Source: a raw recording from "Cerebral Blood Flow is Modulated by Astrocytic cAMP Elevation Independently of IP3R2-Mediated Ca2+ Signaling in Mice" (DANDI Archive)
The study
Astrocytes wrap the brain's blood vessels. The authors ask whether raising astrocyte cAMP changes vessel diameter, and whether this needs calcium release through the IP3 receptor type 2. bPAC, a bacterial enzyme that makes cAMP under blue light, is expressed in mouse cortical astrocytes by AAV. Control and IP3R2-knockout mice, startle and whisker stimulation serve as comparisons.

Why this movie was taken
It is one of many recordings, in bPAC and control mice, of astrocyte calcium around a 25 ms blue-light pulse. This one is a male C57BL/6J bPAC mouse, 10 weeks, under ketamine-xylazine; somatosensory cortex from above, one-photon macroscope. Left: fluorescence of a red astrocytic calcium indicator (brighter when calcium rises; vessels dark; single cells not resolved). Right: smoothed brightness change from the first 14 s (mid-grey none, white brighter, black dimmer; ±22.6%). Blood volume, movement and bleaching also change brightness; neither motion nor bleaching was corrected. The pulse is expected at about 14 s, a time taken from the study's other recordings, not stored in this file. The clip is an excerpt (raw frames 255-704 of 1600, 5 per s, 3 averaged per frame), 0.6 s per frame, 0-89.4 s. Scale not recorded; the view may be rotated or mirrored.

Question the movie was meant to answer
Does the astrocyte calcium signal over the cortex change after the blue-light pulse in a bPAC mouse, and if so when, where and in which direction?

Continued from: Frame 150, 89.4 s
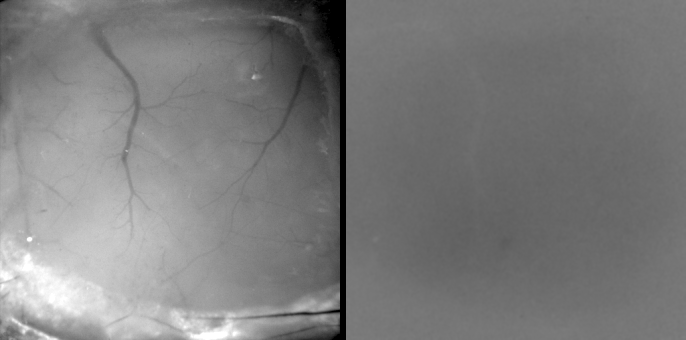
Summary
Astrocytes release calcium from the endoplasmic reticulum when IP3 opens IP3R2, and pumps then clear it. Here bPAC should make cAMP inside them under blue light, to test whether calcium follows. The pooled signal was flat for about 16 s apart from slight dimming. A rise appeared around the central vessel's terminal branches at 16.8 s, was clear by 18.0 to 19.2 s, and neared 20% above baseline at 20.4 s. It passed the map's 22.6% limit by 22.2 s and peaked near 23 to 24 s, at about 25% where the raw fluorescence of the core is unsaturated. The fall took about 10 s, reaching baseline near 34 s. The cortex then dipped to about 5% below it by 42 to 46 s and stayed there, deepest in the former core. Timing differed across the tissue: the outer cortex climbed about a second after the core, and cortex outside the two vessel trees kept relatively more signal as that between them faded. Surface vessels showed no clear change in width.

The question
Mostly answered for the signal, not for its cause. It clearly changes after the expected pulse: upward first, from about 16.8 s, strongest around the central vessel's terminal branches and weaker across much of the window. The flat maps to 15.6 s, the climb from 18.0 to 22.2 s and the decline from 27.0 to 33.6 s show it. In two control recordings of the same study no rise follows the expected pulse, only slow dimming, while four other bPAC recordings, one of them listed under the same subject, rise at about the same time. This makes a light artefact unlikely and supports bPAC as the cause. With no stored pulse time, this recording alone cannot prove it, and it says nothing on whether IP3R2 is needed. The long dip from 36.0 s on is visible, but lower calcium, extra blood and bleaching all remain possible.

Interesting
First, outer cortex responds later and keeps its signal longer: at 29.4 s it still holds about half its peak, the cortex between the trees about a third. Weaker light or bPAC could delay the outer astrocytes, or a messenger could spread through gap junctions. I am fairly sure of the pattern, not the cause. Varying the light spot, mapping bPAC and blocking gap junctions would test it.

Second, the dip follows the response: cortex that rose early and strongly falls below baseline first, and the dip map at 46.2 s closely mirrors the rise. Drained stores or added blood could explain this. The controls also dim most in mid-window, but steadily, without this quick fall and plateau. I am fairly sure of the early match; by 89.4 s continued bleaching could supply over half of the level. Haemoglobin-corrected imaging, a calcium-insensitive red protein and recordings without the pulse would separate them.

Third, a small patch between the upstream trunks rises alongside the core, with weaker signal between, and returns to baseline as early as the shoulder. It may mark local bPAC or a shared input such as noradrenaline. I am unsure; expression maps, adrenergic blockers and light in mice without bPAC would help.

